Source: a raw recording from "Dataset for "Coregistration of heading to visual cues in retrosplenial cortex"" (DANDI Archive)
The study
The authors image calcium activity in posterior dysgranular retrosplenial cortex of awake, head-fixed mice inside a round, air-floated chamber with visual cues on its wall, and ask how this cortex aligns the sense of heading with visual landmarks. Across the dataset, local excitatory neurons or incoming axons are imaged.

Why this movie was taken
It is one of many recordings made across mice, cue layouts and ways of changing heading. Here a motor turns wall and floor around female mouse SKKS089; the stars-and-bars pattern repeats every 180 degrees. Excitatory neurons express GCaMP6s (Slc17a7-Cre transgenic; brighter when calcium rises). One two-photon fluorescence panel, 1.36 µm per pixel, about 650 µm across. The clip covers 0 to 59.6 s of the first rotation block (lit according to the protocol), 150 frames about 0.4 s apart, each averaging 4 raw frames. Timing assumes 10 frames/s, as in the paper; the file states about 20. Heading starts at 131 degrees and advances about 20 degrees/s; full turns end at 18.2, 36.1 and 54.2 s. Cue positions are not recorded. Sideways motion was corrected; focus shifts remain. Averaging and the slow indicator hide fast events. Contrast is fixed; orientation may be rotated or mirrored.

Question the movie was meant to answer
Does the activity of individual neurons relate to heading relative to the wall cues, and if so, how?

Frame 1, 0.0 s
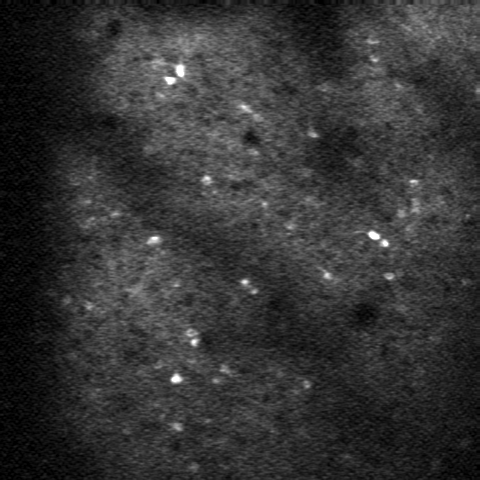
These are excitatory neurons of the posterior dysgranular retrosplenial cortex, a region that receives visual input and, from other work, head-direction signals from the anterior thalamus and related areas. Spikes open calcium channels, and GCaMP6s turns the calcium rise into fluorescence that lingers for a second or more. With the head fixed, the turning wall and floor change heading relative to the cues without vestibular rotation signals, so visual landmarks, and possibly stepping on the moving floor, must supply the information. A neuron bound to one heading should respond once per 18 s turn. One following the local view could respond twice, because the pattern repeats every 180 degrees.

At the start, heading 131 degrees, activity looks sparse. A few somata about 10 to 15 µm wide are bright, including two close pairs, one with a thin process leaving it, while most neurons merge into a dim neuropil haze of dendrites and axons. Some cells appear as rings, as expected when the indicator is kept out of the nucleus. The dark bands and round gaps are probably blood vessels or their shadows. One frame cannot separate neurons firing now from those with persistently high calcium or indicator; repeated turns are needed to show heading tuning.

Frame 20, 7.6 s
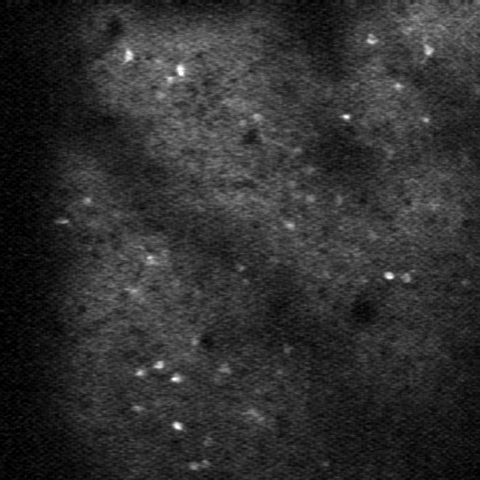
Activity is passing from one set of excitatory neurons to another as heading advances about 150 degrees, to roughly 283. The close pair with the process, among the brightest cells at the start, has faded: the smaller partner went first, and the larger was dim by 4 s, with only a weaker rise at 5.2 s. Their initial brightness was therefore a calcium transient, not simply high indicator. The neuron beside the round vessel gap doubled its signal within the first 0.4 s, faded by 4.4 s and was bright again from 5.2 s. Two neurons near the close pair peaked around 1.6 to 2.4 s and then declined. A neuron near the upper-left pair came on by 2.4 s and again from 5.2 s, and one beside the large dark patch rose at 5.6 s.

Several of these onsets coincide at 5.2 to 5.6 s, so a shared event contributes; a depth shift is possible, since vessel shadows would stay in place through one. The differing courses of neighbours and even close partners still favour individual spiking, smoothed by slow calcium clearance and GCaMP6s decay.

Staggered onsets fit different preferred headings or views, but drifting spontaneous activity could look the same. The cue pattern has not yet repeated; that comes at about 9 s.

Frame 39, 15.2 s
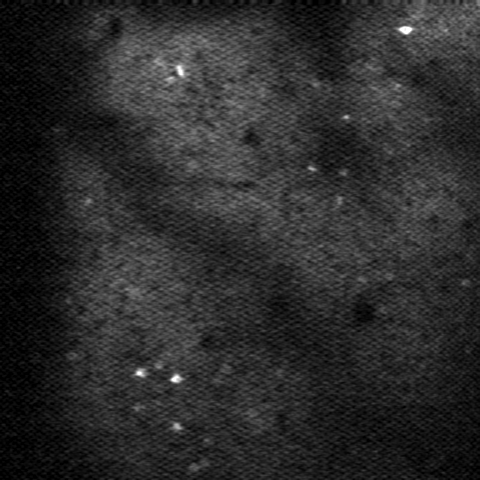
Activity keeps moving between excitatory neurons as heading goes through 0 to about 72 degrees. The neuron by the upper-left pair and the brighter of two beside the round vessel gap stay active through 8.8 s, then fade by 11.2 s, a decline over a few seconds that fits spiking stopping and GCaMP6s decaying. Another neuron, in mid-field, lights up around 11.2 s and stays visible to the end, while a neuron in the upper right appears near 14 s and is now the brightest. The intervening vessel gaps stay put, and two lower-left cells stay bright throughout, perhaps from sustained firing or high resting calcium.

The view repeated at about 9.1 s. A neuron with a thin process brightened near 8.8 s and faded by 11.2 s, but one peak cannot show whether it follows the repeating view. The late bright cells will be informative if they recur about 9 or 18 s later. Patterned noise in the latest frame makes its general dimming unreliable as a fall in activity.

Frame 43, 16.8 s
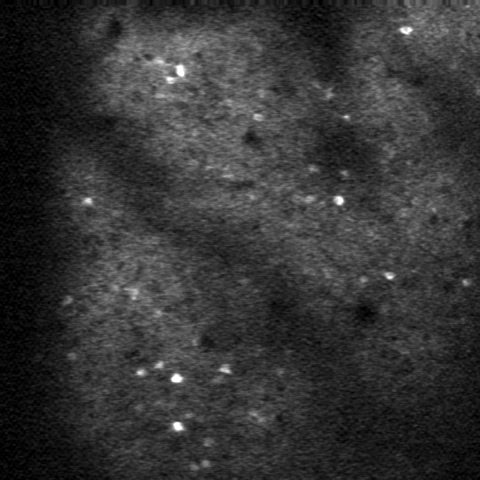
Several excitatory neurons become active as heading moves from about 72 to 104 degrees, close to completing the first turn. A cell beside the round vessel gap rises from 15.6 s onward, and cells in the lower field and upper centre build from about 16 s. A neuron below the large dark patch, barely visible at 16.4 s, is bright by 16.8 s, as a burst of spikes could produce. The mid-field neuron and one of the bright lower-left cells fade, while the upper-right neuron dims enough to show its indicator-poor nucleus.

The cell beside the vessel gap is the one active near 7.6 s, half a turn earlier, so its return could reflect the repeating view. It was also bright from 0.4 to 2.4 s, however, at headings of about 140 to 180 degrees, so its bouts do not yet follow a simple 9 s rhythm and the recurrence could be chance.

Neuropil and several other cells also brighten together at 16.8 s, with sharper gaps, so a small focus shift may add to a shared rise in activity.

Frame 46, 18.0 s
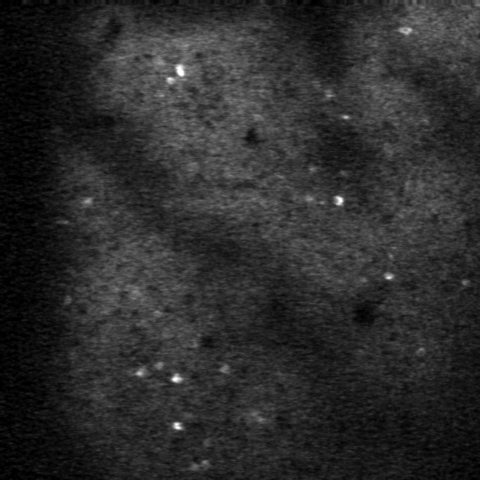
The burst of activity near 16.8 s is subsiding as heading moves from about 104 to 127 degrees, almost back to its starting value. The upper-centre neuron fades into the neuropil by 17.6 s, and the lower-field cell weakens, as expected when spiking stops and calcium clears. The neuron below the large dark patch stays bright but loses signal on one side, probably exposing its indicator-poor nucleus. The cell beside the round vessel gap dims only slightly. One neuron goes against the trend: a faint cell at the lower right appears around 17.2 s and persists. Because neuropil and most somata dim together, a slight focus change may contribute to the overall decline.

Apart from the upper-left pair, no close pair is as bright as the one with the process was at the start. That weakens a fixed heading preference for it, though its initial transient may predate rotation, and its response could still come slightly later.

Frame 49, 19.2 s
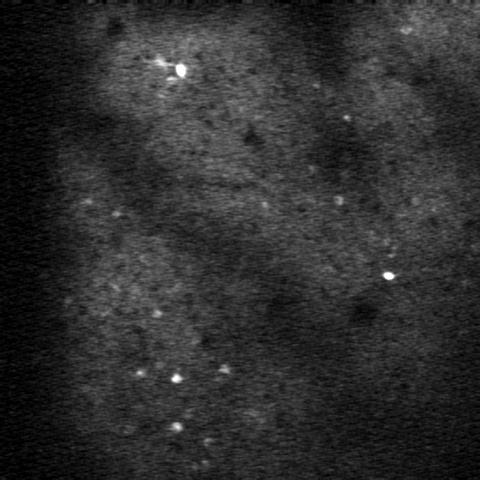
As heading crosses the starting direction, to about 151 degrees, two excitatory neurons become strongly active. The larger cell of the upper-left pair brightens from 18.4 s, together with a process beside it that ends in a brighter swelling. The process may be its dendrite, where back-propagating spikes could raise calcium, or it may belong to an active neighbour; a small focus shift could also help reveal it. The cell beside the round vessel gap climbs to its brightest yet, while the neuron below the large dark patch fades steadily. These opposing changes make uniform dimming or refocusing an insufficient explanation.

The vessel-gap cell is now bright at headings close to those at which it shone between 0.4 and 2.4 s, one turn earlier, so heading tuning is possible. It was also bright in between, at about 5 to 10 s, which fits one preferred heading poorly. The close pair that was bright at the start is still dark at 151 degrees, a heading at which it was bright in the first turn, so any fixed preference would have to be loosely timed.

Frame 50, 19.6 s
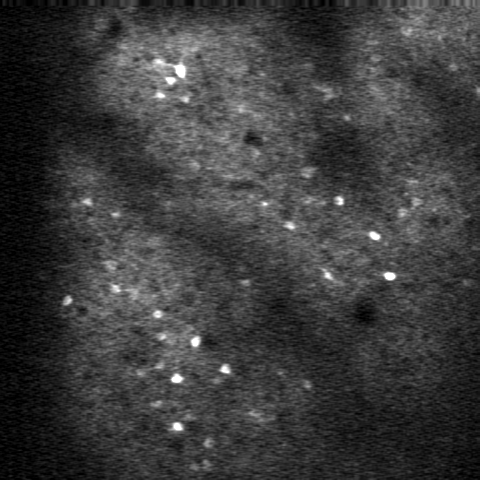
Many excitatory neurons brighten together within 0.4 s, while heading advances only about 8 degrees, to roughly 159. About thirty somata rise across the field: beside the lower-left vessel gap, near mid-field, above the round vessel gap and around the upper-left pair, whose smaller partner also brightens. The neuron below the large dark patch, which had been fading, is bright again. The strongest riser is the larger cell of the close pair that was bright at the start; its smaller partner stays dark.

Such synchrony is hard to explain by separate preferred headings. The imaged tissue has probably moved: the corrected frame has a wider blank edge, vessel gaps and somata look crisper, and the process beside the upper-left pair and a lower-left cell dim as others appear. A depth change would bring some cells into focus and lose others. A movement or arousal could also trigger a shared burst, which GCaMP6s can report this quickly, so both may contribute.

The close-pair cell has therefore returned about one turn after its first response, as heading tuning would predict, but inside a shared event that makes this weak evidence. Some of the earlier joint brightening at 16.8 s may have the same origin. The vessel-gap cell stays bright, so its rise began before this event.

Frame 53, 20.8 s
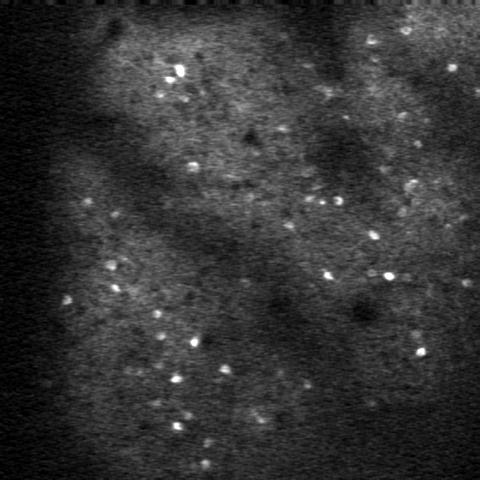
The population now separates into what was probably a shared event and at least one neuron responding on its own, as heading advances from about 159 to 183 degrees. By 20.0 s several upper-right neurons, an upper-centre neuron and a ring-shaped cell on the left become visible together, while a mid-field cell vanishes. As the blank edge narrows too, this exchange within 0.4 s fits tissue returning toward its earlier depth, supporting a movement contribution at 19.6 s.

A neuron in the lower right behaves differently: barely visible at 20.0 s, it is clear at 20.4 s and brighter at 20.8 s, while neuropil and many somata dim. This stepwise rise against the trend suggests calcium building up during spiking, though a local depth change cannot be excluded. It had glowed faintly near 17.2 s; its recurrence half a turn or a full turn later would test tuning.

The vessel-gap cell and larger upper-left cell stay bright, so their signals outlast the disturbance. The larger cell of the close pair also holds its brightness to 20.4 s and then declines gradually, more like calcium clearing than a brief shift into focus. The neuron below the large dark patch again shows an incomplete ring, consistent with its indicator-poor nucleus.

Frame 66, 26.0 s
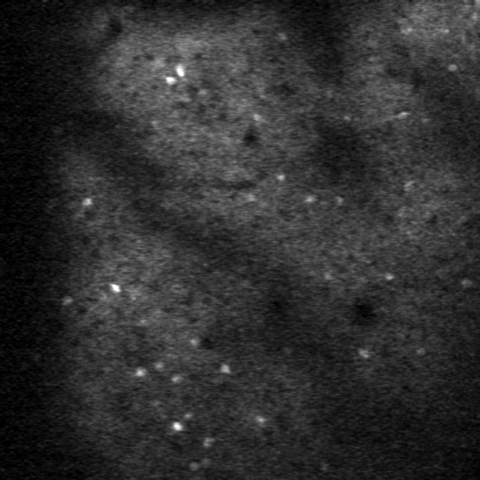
The raised activity around the 19.6 s disturbance is dying away, and a smaller set of excitatory neurons becomes active as heading advances from about 183 to 288 degrees. The lower-right neuron and the cell beside the lower-left vessel gap fade mostly by 24.4 s, a decay over seconds that fits spiking stopping and calcium clearing. Against this decline, a left-hand neuron and a persistently bright lower-left cell strengthen by 23.2 s, a lower-field cell builds to about 25.2 s, and neurons in mid-field and below the round vessel gap emerge around 24.4 to 25.2 s. Staggered onsets suggest separate spiking, but a thin process and a curved vessel shadow also show more clearly, so a depth shift may contribute.

Heading now nearly matches that at 7.6 to 8 s. If the vessel-gap cell is the one active then, its dimness now argues against reliable tuning to either heading or the repeating view. The larger upper-left cell stays bright for much of the interval, so its response is broad or sustained.

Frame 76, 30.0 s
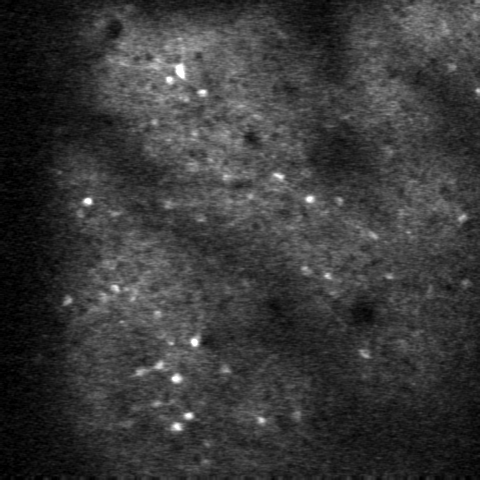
A quieter spell gives way to a sudden shared brightening as heading moves from about 288 through 0 to roughly 8 degrees. Several lower-field neurons lose signal by 28.0 s. Against that dimming, a neuron on the upper left margin strengthens by 28.8 s, and the larger upper-left cell, almost lost at 27.6 s, recovers sharply by 28.8 s, so these two probably began spiking on their own.

Between 29.2 and 30.0 s, neurons beside the lower-left vessel gap, in mid-field and next to the upper-left pair brighten together, with neuropil and fine processes. Synchronous firing, perhaps from arousal or movement, could explain this, but a focus shift probably contributes. One persistently bright lower-left cell, dim by 29.2 s, doubles its signal by 30.0 s. The left-hand neuron that came on near 22.8 s instead keeps declining overall, so uniform brightening is insufficient.

The shared event comes about 10 s after the one at 19.6 s, not the 9 s of the repeating view. The larger upper-left cell was bright for most of 18 to 26 s, so its recovery here is better read as the end of a short gap in activity or focus than as a response to one heading or view.

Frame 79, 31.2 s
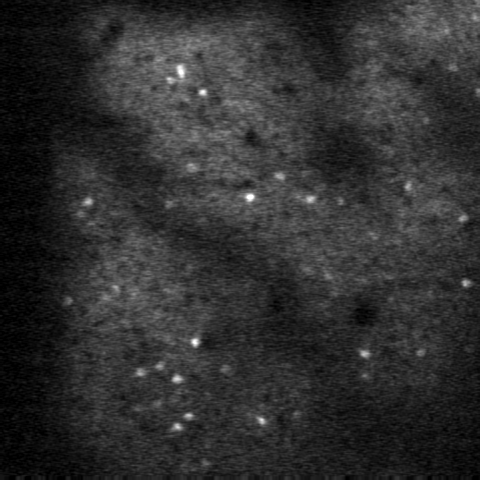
The shared burst is subsiding while one mid-field excitatory neuron starts its own strong response, as heading advances from about 8 to 32 degrees. That neuron is barely above the neuropil at 30.0 s, bright within 0.4 s, near its peak at 30.8 s and only slightly dimmer at 31.2 s. A short burst of spikes probably drove this jump, with slow calcium clearance and GCaMP6s decay sustaining it. Its neighbours toward the large dark patch fade meanwhile, as do the left-hand neuron, both cells of the upper-left pair and the neuropil. A cell at the right edge brightens by 30.4 s, and others to the right emerge later, so uniform refocusing cannot explain everything, though the softer fine texture suggests some depth change.

This neuron was dark at the same headings one turn earlier, near 12 to 13 s. The neuron that did respond then, about 90 µm away beside the large dark patch, is dark now. Neither therefore shows a heading response that repeats from turn to turn, unless a depth change has swapped which of them is in focus.

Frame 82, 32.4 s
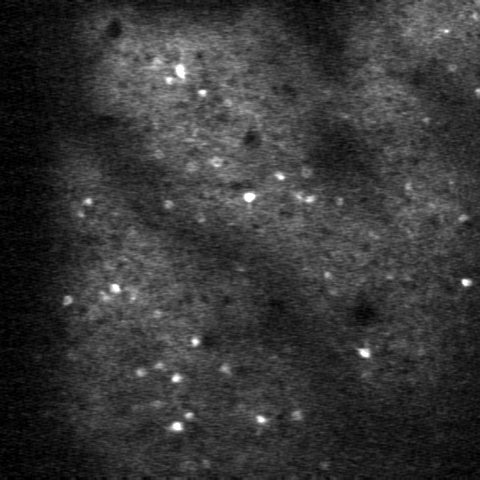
The mid-field excitatory neuron continues its strong response as heading advances from about 32 to 56 degrees, while much of the surrounding population dips and then brightens. It stays bright at 31.6 s, when neuropil and most somata dim, and is very bright at 32.4 s with a faint process below it. Renewed spiking probably keeps its calcium high. Because it was silent over these headings in the first turn, a stable heading preference is not supported.

The neuron just below the round vessel gap and one at the right edge also strengthen from 31.6 s, and a left-hand cell recovers from near invisibility. However, at 32.4 s several indicator-poor nuclei resolve as rings and upper vessel gaps sharpen, so refocusing probably explains part of this shared rise; arousal or movement could add to it. The neuron beside the lower-left vessel gap does not join, and the fainter one to the right of the round gap fades, so uniform brightening is insufficient.

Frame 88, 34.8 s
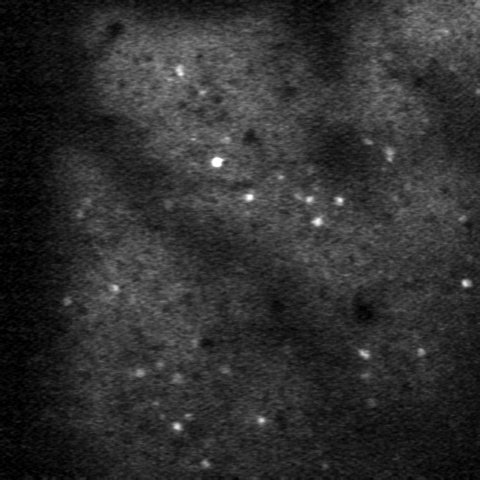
Activity spreads from the mid-field excitatory neuron to a ring-shaped neighbour as heading advances from about 56 to 104 degrees. The neighbour starts as a dim ring around its indicator-poor nucleus, climbs from 32.8 s, is the brightest cell by 34.0 s and holds that level to 34.8 s. A burst of spikes probably drives this rise, since both upper-left cells and the neuron beside the lower-left vessel gap decline meanwhile. Uniform refocusing would not produce such opposite changes. The mid-field cell holds its peak to about 33.6 s and has lost only a little by 34.8 s, so its response spans more than 80 degrees of heading.

Two neurons below the large dark patch also rise, one by 33.2 s and the other between 33.2 and 34.0 s, and a lower-right cell appears around 33.6 s. The first of these and the lower-right cell sit where neurons became active at about 16.8 and 17.2 s, so they probably returned a little under one turn later, at somewhat earlier headings. Both had also been active near 20 s, however, and the second neuron below the patch was silent in the first turn, so this is modest support for heading tuning at best. The wider dimming at the end may partly reflect a focus change.

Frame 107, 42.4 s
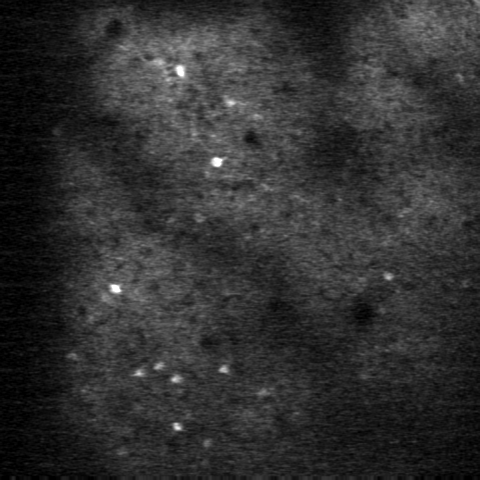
Activity moves to a different set of excitatory neurons as heading advances from about 104 to 256 degrees. The ring-shaped neighbour fades through 37.2 s, is lost in the neuropil by 39.2 s, reappears as a faint ring at 40.0 s and is bright again by 40.4 s. Calcium probably cleared and a new spike burst followed. Its two rises are about 7.6 s apart rather than 9 s, so view tuning would need a broad or variable response.

The mid-field cell also fades and shows only a brief flicker at 40.4 s, half a turn after its strong response. This argues against the repeating view for that cell, unless it left focus.

Between 36.0 and 37.2 s the larger upper-left cell, nearly lost at 36.0 s, strengthens and stays bright. It has now been bright across most headings with gaps near 14.4, 27.6 and 36 s, so its rises do not mark one heading or view. The vessel-gap cell stays dark as heading passes 131 to 170 degrees, where it was bright in the first two turns, and so does the larger cell of the close pair. Both lose a reliable heading preference, if still in focus.

The left-hand neuron, a cell below mid-field and one in the upper right brighten in the same interval, so a depth shift may contribute; the last two then fade while the left-hand neuron persists.

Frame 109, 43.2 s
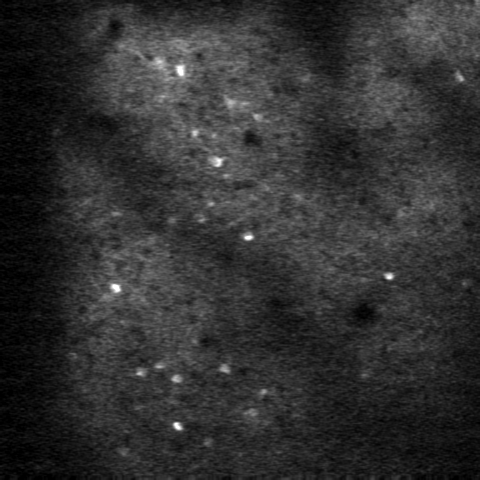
A new excitatory neuron switches on below mid-field as heading advances from about 256 to 272 degrees. It is lost in the neuropil at 42.4 s, clear by 42.8 s and stronger at 43.2 s. Because the larger upper-left cell and left-hand neuron stay bright, spiking that adds calcium step by step is the likeliest cause. It was silent at these headings in both earlier turns, so a fixed heading preference is not supported. A response near 52 s, half a turn from now, would fit the repeating view, although none came at the matching views before.

The bright ring-shaped neuron below the upper-field vessel gap dims and becomes uneven, while a smaller cell nearby, one at the upper right and one above the right-hand vessel gap strengthen. These opposing changes could reflect separate spiking, but a thin process near the upper-left cell also appears, so a small depth shift probably contributes.

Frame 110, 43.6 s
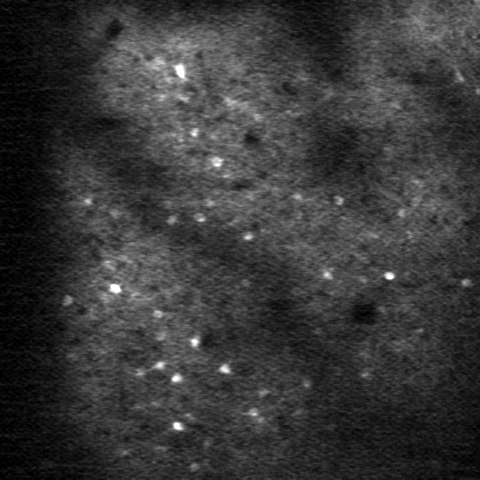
Many excitatory neurons appear together within 0.4 s as heading advances only about 8 degrees, to roughly 280, so separate preferred headings are an unlikely cause. The neuron beside the lower-left vessel gap goes from barely visible to bright, and others emerge on the left, right of mid-field and at the right edge, several as rings around indicator-poor nuclei.

A depth shift probably dominates. A lower-left cell fades as a thin process between it and its neighbour comes into view, and the upper-right cell is replaced by a narrow process. Shared spiking during movement or arousal may add to it. Similar events came near 19.6 and 29.2 to 30.0 s, at very different headings and spaced by neither 9 nor 18 s, which argues against cue locking.

The mid-field neuron that had just switched on dims faster than GCaMP6s usually decays, so its earlier rise may also have been partly focus. The larger upper-left and left-hand cells stay bright throughout.

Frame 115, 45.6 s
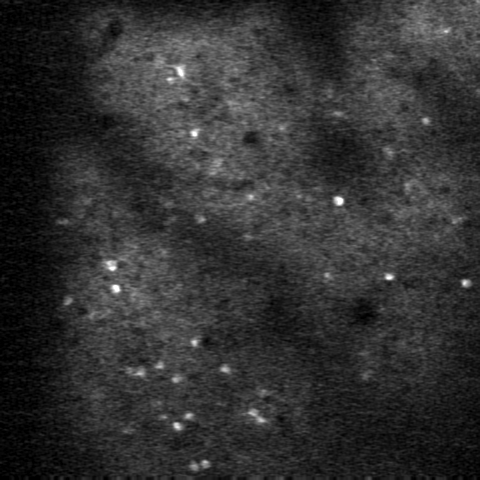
The shared event is subsiding, and one excitatory neuron stands out from it as heading advances from about 280 to 320 degrees. The neuron below the large dark patch turns from a dim ring into a bright, filled soma by 44.0 s and stays bright while neuropil dims. A spike burst probably raised its calcium, although a depth shift could also fill in the ring. If it is the cell that rose near 16.8 s and again between 33.2 and 34.0 s, it now responds at nearly the opposite heading, favouring the repeating view; no such response was noted near 25 s, though.

A neuron next to the left-hand cell also builds from 44.0 to 44.8 s and persists. The cell below the upper-field vessel gap fades over about a second, as calcium clearance would allow.

The smaller upper-left partner and several lower-field cells appear together at 44.0 s, so focus probably contributes there.

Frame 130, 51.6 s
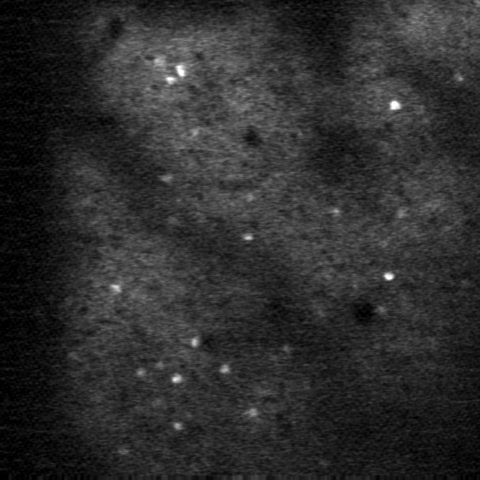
Activity passes from the neuron below the large dark patch to a neuron in the upper right as heading advances from about 320 through 0 to 79 degrees. The first fades from 46.4 s, is weak by 48.8 s and is essentially lost by 49.6 s, consistent with spiking stopping, then calcium clearance and GCaMP6s decay. The second is faint at 49.6 s, becomes the brightest cell on the right by 50.4 s and stays bright, as a spike burst would produce. It was silent at these headings in the two earlier turns, and the upper-right cell that fired near 14 s, about 100 µm away, stays dark now. Neither therefore repeats with heading.

The mid-field neuron, one turn after its strong response, shows only a modest increase near 48.4 s on activity already present since 43.6 s, which weakens a heading interpretation. The neuron below it that switched on at 42.8 s rises again from 50.0 s and peaks at 51.2 s, about 8 s after its first peak and without a shared event. That is a little under half a turn, so it could follow the repeating view, but it stayed silent through the first two turns. The smaller upper-left partner also strengthens by 48.8 s while the upper left-hand neuron fades, so uniform refocusing is insufficient.

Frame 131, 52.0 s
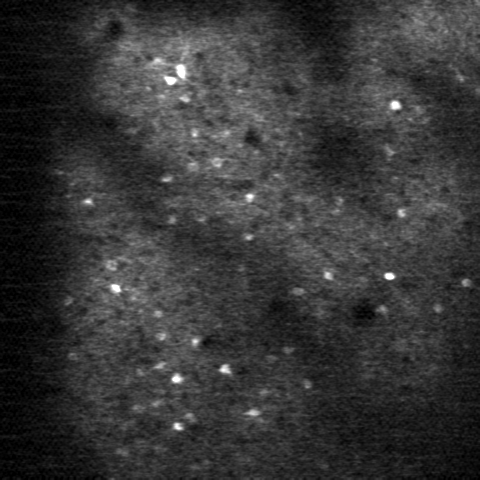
Many excitatory neurons become visible together within 0.4 s while heading advances only about 8 degrees, to roughly 87, so a shared event is more likely than separate heading preferences. Several somata resolve as rings around indicator-poor nuclei and neuropil texture sharpens, which suggests a depth shift. Movement- or arousal-linked spiking could add to it. The lower mid-field neuron dims while the one above it brightens strongly, so uniform brightening is insufficient; local focus or separate spiking could explain the exchange.

The dimming lower neuron is the one that switched on near 43 s. Its second response had already peaked at 51.2 s, before this event, so the timing does not come from the shared brightening. The upper neuron is the mid-field cell that was strongly active near 32 s; its rise belongs to the shared event and says little about tuning.

This event follows the one at 43.6 s by 8.4 s, close to half a turn, and the joint rise at 16.8 s had a similar view. Those near 19.6 and 30.0 s did not, so cue locking remains doubtful. The upper-right neuron stays bright with little change, consistent with its earlier, independent response.

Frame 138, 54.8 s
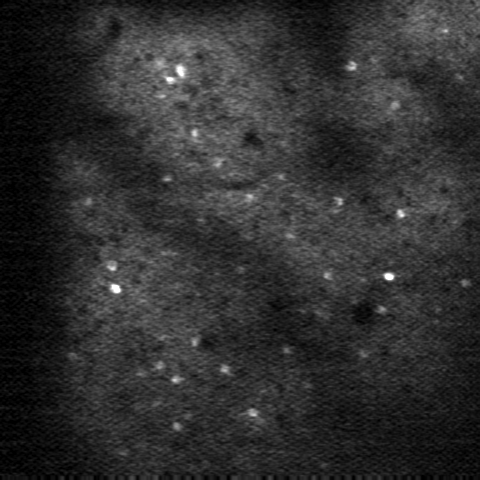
The shared event subsides, leaving a few excitatory neurons on their own time courses as heading advances from about 87 through the starting direction to 143 degrees. The ring-shaped neuron below the upper-field vessel gap rises by 52.4 s, peaks near 52.8 s and fades over two seconds, while the upper-right neuron weakens from 52.8 s. Both declines fit spiking stopping and calcium clearing.

Against the general dimming, a neuron left of and above the upper-right one, barely visible at 52.8 s, is clear by 53.6 s and lasts, probably through a spike burst. It was last active near 36.8 to 38 s, slightly less than one turn ago and at somewhat later headings, so it is one of the better candidates for heading tuning. It was silent at these headings near 18 s, though, and two responses are few. The neuron below the large dark patch also strengthens into a ring by 53.6 s, at about 119 degrees. It rose near 16.8, 33.6 and 44 s, at similar headings or nearly half a turn away, which hints at the repeating view. It also joined the shared events near 19.6 and 30 s and had no clear response near 25 s, so the hint is weak.

A curved vessel shadow sharpens by 54.4 s, so a small depth shift probably adds to the late dimming.

